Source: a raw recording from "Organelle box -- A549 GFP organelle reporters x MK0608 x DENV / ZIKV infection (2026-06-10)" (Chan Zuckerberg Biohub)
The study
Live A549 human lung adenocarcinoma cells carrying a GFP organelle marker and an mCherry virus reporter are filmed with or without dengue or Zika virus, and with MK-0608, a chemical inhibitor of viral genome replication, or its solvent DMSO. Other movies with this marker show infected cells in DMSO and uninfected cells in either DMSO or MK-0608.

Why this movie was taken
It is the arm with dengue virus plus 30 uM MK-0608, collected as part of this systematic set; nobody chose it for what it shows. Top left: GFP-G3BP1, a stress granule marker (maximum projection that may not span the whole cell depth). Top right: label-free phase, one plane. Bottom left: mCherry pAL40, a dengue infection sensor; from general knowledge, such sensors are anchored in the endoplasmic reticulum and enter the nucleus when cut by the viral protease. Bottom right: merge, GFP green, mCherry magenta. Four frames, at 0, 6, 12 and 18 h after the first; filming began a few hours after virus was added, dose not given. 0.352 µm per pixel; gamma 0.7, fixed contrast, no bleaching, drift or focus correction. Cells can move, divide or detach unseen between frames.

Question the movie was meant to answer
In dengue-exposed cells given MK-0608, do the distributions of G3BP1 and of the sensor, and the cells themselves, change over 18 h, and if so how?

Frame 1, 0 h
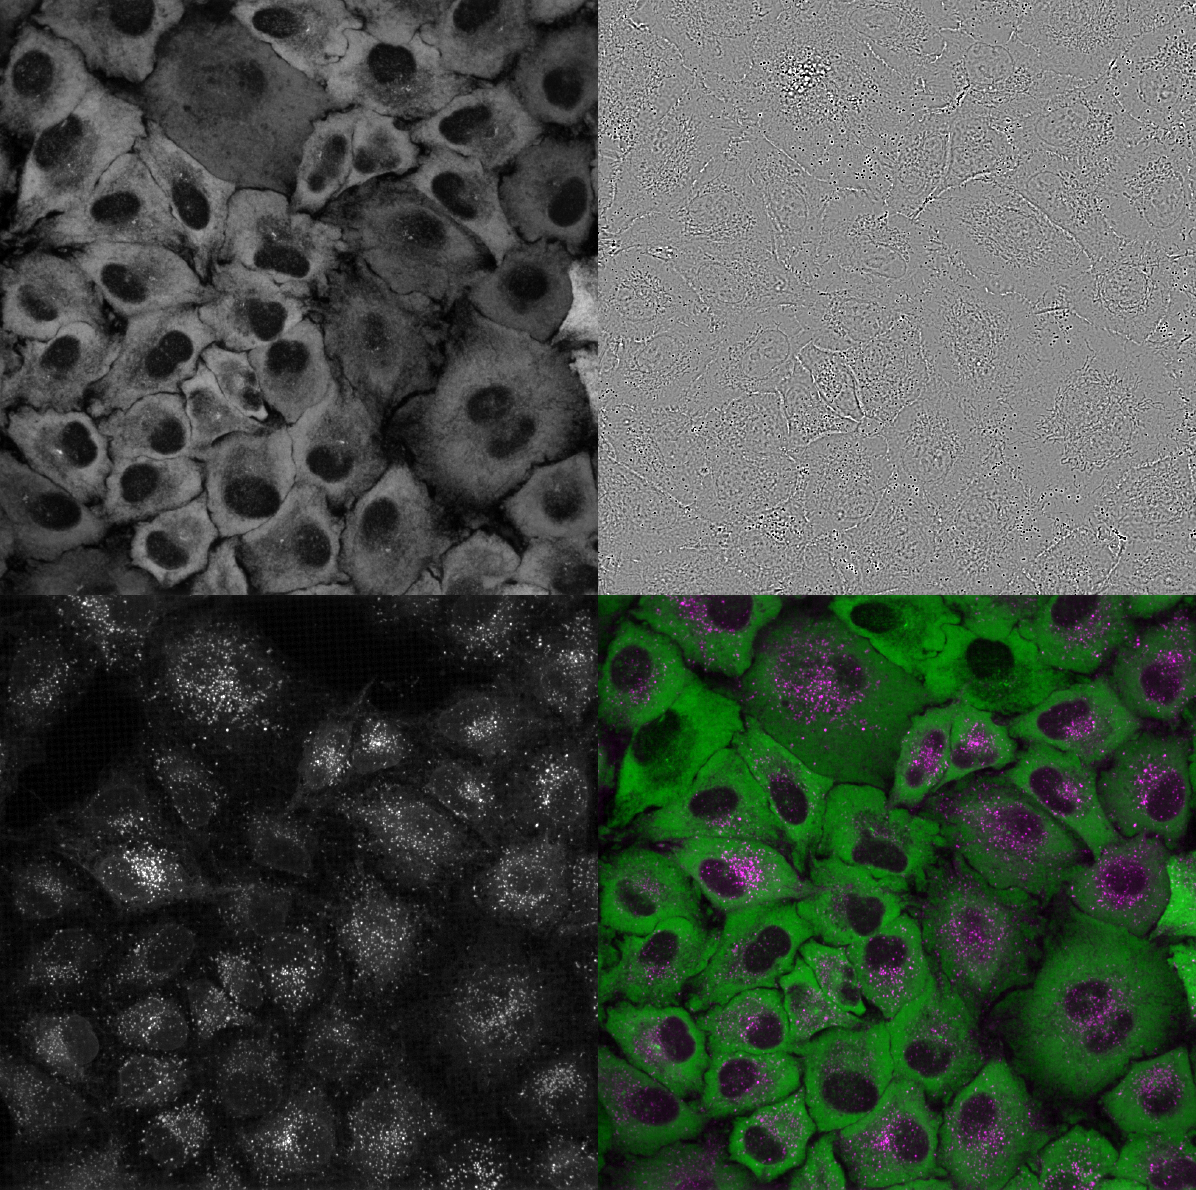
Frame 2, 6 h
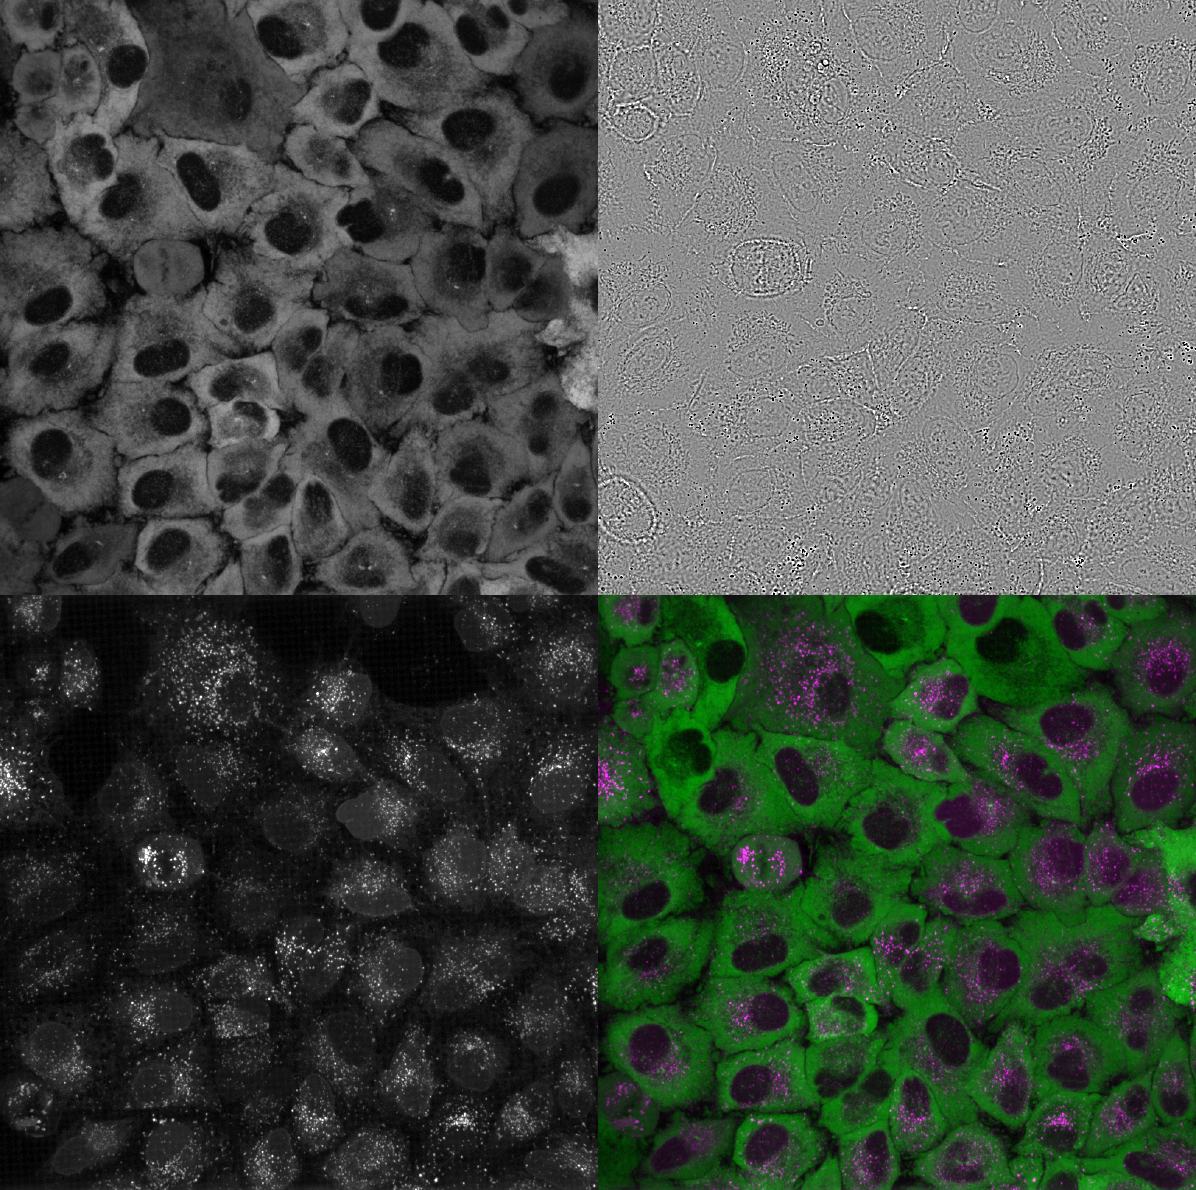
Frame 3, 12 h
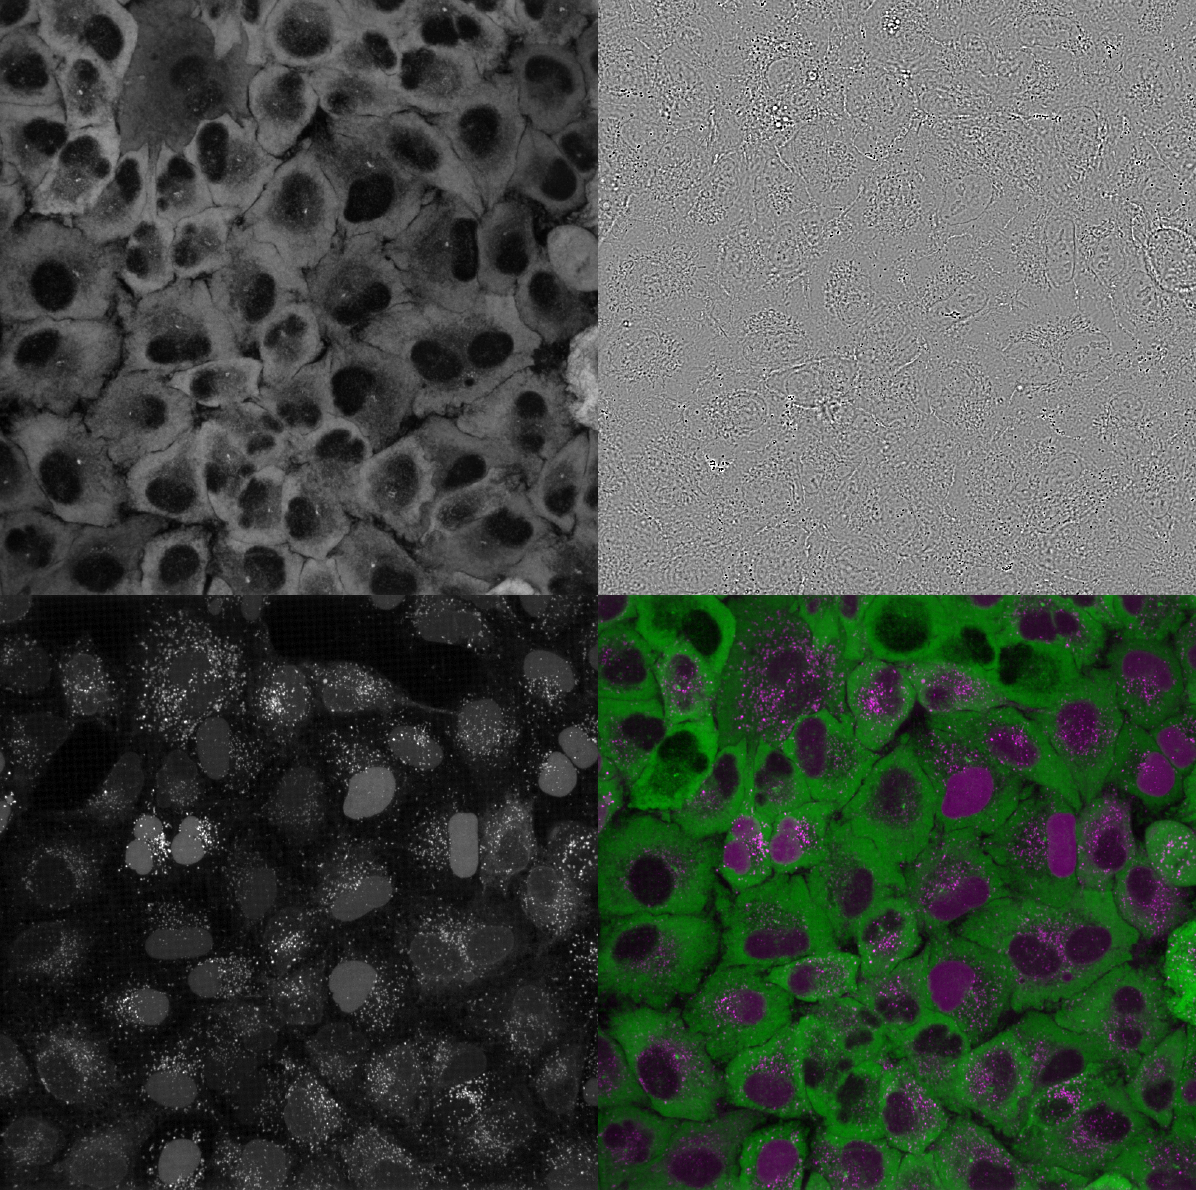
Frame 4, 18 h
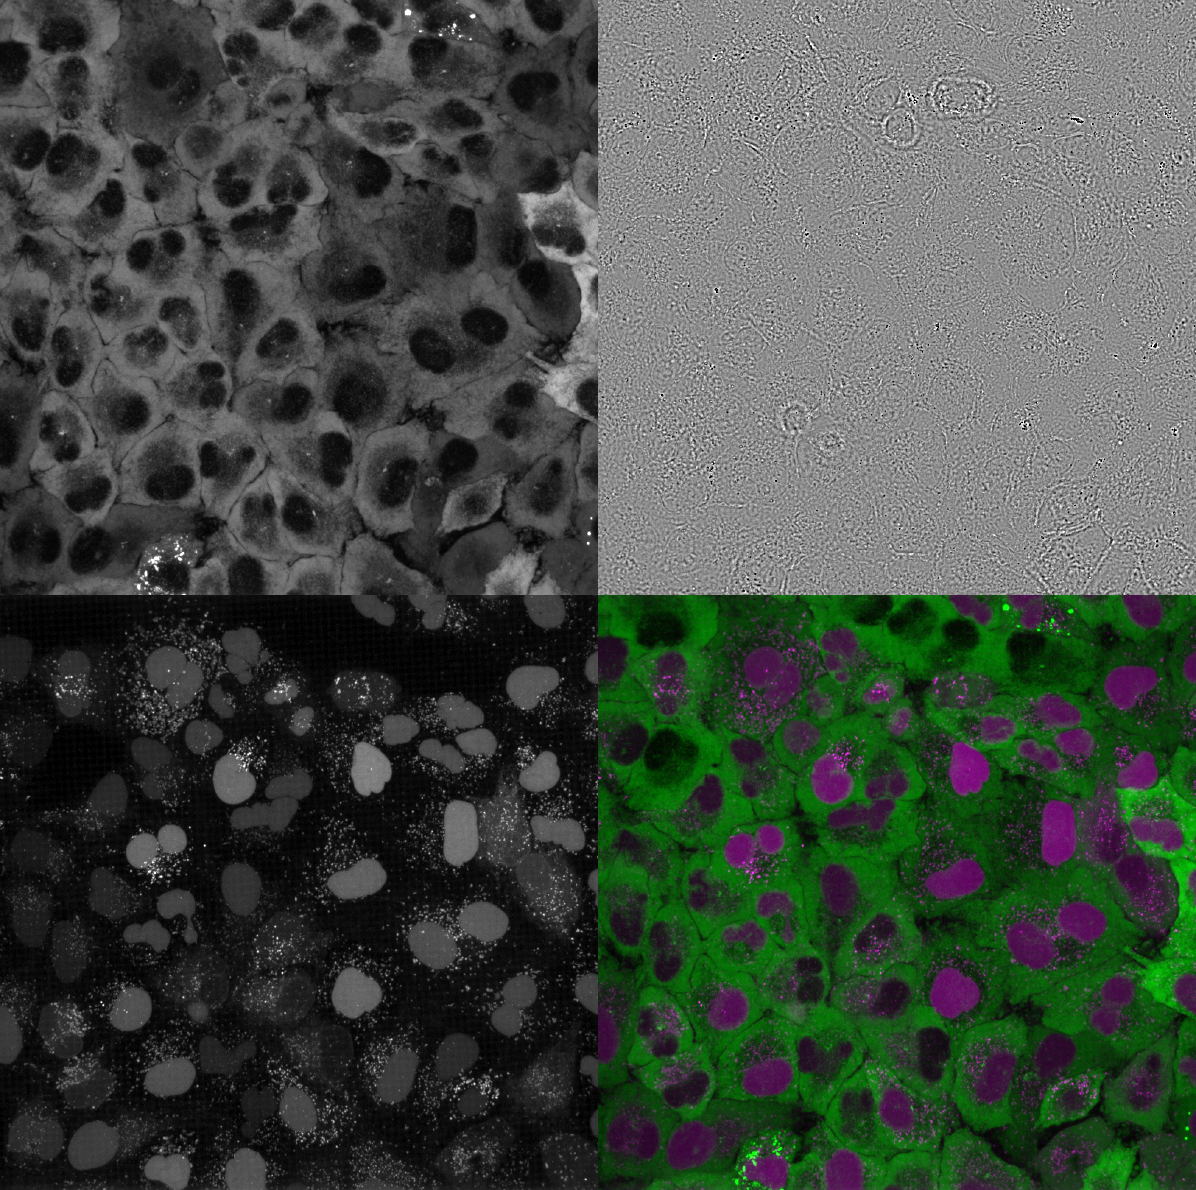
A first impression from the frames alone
Nuclear sensor release is delayed but not prevented in dengue-exposed cells given MK-0608. Seen: nuclei are mostly dark at 0 h and few are filled at 6 h. About 20 of 66 measurable nuclei exceed their cytoplasm twofold at 12 h, and about two thirds at 18 h, with G3BP1 still excluded from them. Compared with the infected DMSO field, release runs about 6 h late; uninfected fields do not show it. Known: a polymerase inhibitor should leave only protease made from incoming genomes. Inference: either a little protease cuts stable sensor cumulatively, so the sensor overstates replication, or replication escapes the drug. Steep recruitment of new nuclei late in the movie would be odd for incoming genomes alone, but a fixed threshold applied to slowly accumulating mCherry could also produce it.

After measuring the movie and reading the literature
Antiviral delays, not prevents, dengue sensor release
In one well of dengue-exposed cells given the antiviral MK-0608, a sensor thought to enter the nucleus when the viral protease cuts it still did so in 112 of 150 measured cells by 18 h, hours later than in one infected well without the drug.

First, what is missing: no stain for viral RNA or protease, no second drug dose, no non-cleavable sensor and one well per arm. The cause of the delay is therefore inferred.

The mCherry sensor is thought to sit in the endoplasmic reticulum until the dengue protease cuts it, when the fluorescent part enters the nucleus (general knowledge in the record). MK-0608 should stop the virus copying its genome, leaving only protease made from incoming genomes.

The observation holds. In the main field 0/50 nuclei exceed twice their surroundings at 0 h, 5/51 at 6 h, 16/44 at 12 h and 37/50 at 18 h. Three drug fields together reach 112/150 at 18 h, ranging from 31/52 to 44/48. Two infected DMSO fields reach 44/71 by 6 h and 57/64 by 12 h. An uninfected field with the drug stays unfilled (0/43 at 18 h, though up to 5/38 false positives earlier).

The delay is clear at 6 and 12 h, but its length is not fixed. At 12 h it is about 8 h pooled and 3.8-9.9 h by field pair, so the first reader's 6 h stands as possible. At 18 h the DMSO arm has plateaued, and with loose masks counting all cells the arms do not differ (147/228 against 84/134).

A fixed cut-off on accumulating mCherry does not explain it: the main-field total rises only 9%, while the perinuclear pool halves and nuclear brightness more than doubles. Shared contrast, low saturation and the uninfected field argue against display or projection. The fields do not detectably overlap.

Perinuclear sensor is lost faster with time in the drug arm (log loss per 6 h 0.05, 0.17, 0.58), as rising protease would do. The main field shows this only weakly with loose masks (0.29, 0.37). The simplest reading is leaky inhibition: published EC50 values of 5-15 uM put 30 uM only a few-fold above half-effect. Protease building up from incoming genomes after a lag, or a weaker virus dose in the drug well, is not excluded.

No paper accompanies the data. The nearest result is PMC5697845, where a related nucleoside lowers a dengue protease-sensor signal in a graded way; PMC9640912 times such a sensor live, with no polymerase inhibitor in the passages read. What is left as new is only the image-based timing under MK-0608 in A549: a useful caution, and a new case of a known kind.

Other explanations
1) Replication blocked; protease from incoming genomes cuts a stable sensor cumulatively. About 0.18. For: cutting is irreversible, and most DMSO nuclei are positive (67/74), so input looks high. Against: accelerating loss and strong depletion. Not excluded: linear protease build-up after a lag would give a ratio of about 2-3, inside the interval and the field range.
2) Less effective virus or a later start in well D3 than C3, unrelated to drug. About 0.17. One well per arm; cannot be tested here. Field differences within D3 are as large as several hours of lag.
3) Drug added late or slowly activated, so replication was already seeded. Overlaps with the best explanation; untestable here.
4) Fixed threshold on accumulating mCherry. About 0.02. Against: threshold-free medians shift, the perinuclear pool drains, cuts 2-8 agree at 12 h. Panel mean does rise 9% in the main field, too little to double nuclear brightness.
5) Virus-free nuclear entry caused by drug or time. About 0.02. Uninfected + drug nuclear median 0.045, 0.038, 0.038, 0.038.
6) Projection, display or excerpting. About 0.01. The record does not say whether mCherry is one plane or a projection. A projection adds out-of-focus cytoplasm over nuclei and could blunt or raise N/C, but not create filled nuclei in infected wells only, as contrast and layout are shared. Averaging hides cell-to-cell timing; 6 h sampling limits the lag estimate.

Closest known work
NEAREST: PMC5697845 (opened by passages): DENPADS, a dengue-protease-released nuclear (Cre) sensor; cells at m.o.i. 5 were then given 2'-C-methyladenosine, a close chemical relative, and the 24 h readout fell dose-dependently, agreeing with virus yield. Same: polymerase nucleoside, protease-release sensor, graded reduction. Left as new: only the image-based timing, late filling after a near-blank 6 h, with MK-0608 in A549.
PMC9640912 (opened by passages): FlavER, ER-anchored reporter entering the nucleus on dengue protease cleavage; from about 8 h, half maximum about 14 h after infection at MOI 10, none in mock. Same sensor principle; U2OS; no polymerase inhibitor in the passages read.
PMC4862633 (opened by passages): 7DMA (same molecule as MK-0608, established knowledge): EC50 5-15 uM across several flaviviruses; for Zika, addition can wait to about 10 h without much loss, and 11 uM nearly abolishes antigen. Same drug; other virus, cells and readout.
PMC12336820 (opened by passages): later protease-reporter work; passages show no such drug test.
PMC8100109 (abstract opening only): single-cell timing of poliovirus replication.

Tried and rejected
My earlier claim that 6 h is too short is withdrawn: field-pair lags at 12 h span 3.8-9.9 h. The 18 h lag is not used, since it falls to 0 under loose masks with all cells. First segmentation returned no output, then was rewritten; its masks took in perinuclear cytoplasm and gaps, so stricter masks, wider ring and gap filter followed, and strict, mid and loose masks were compared. Rejected: threshold artefact, saturation, virus-free drug effect, overlapping fields. Pooled distributions differ from a pure 6 h shift (KS p = 0.0004 and 1e-7), but cells within one well are not independent replicates, so this is not evidence for a drug-specific shape. Cells were not tracked at 6 h spacing. Lobed nuclei appear in both infected arms and were not pursued.

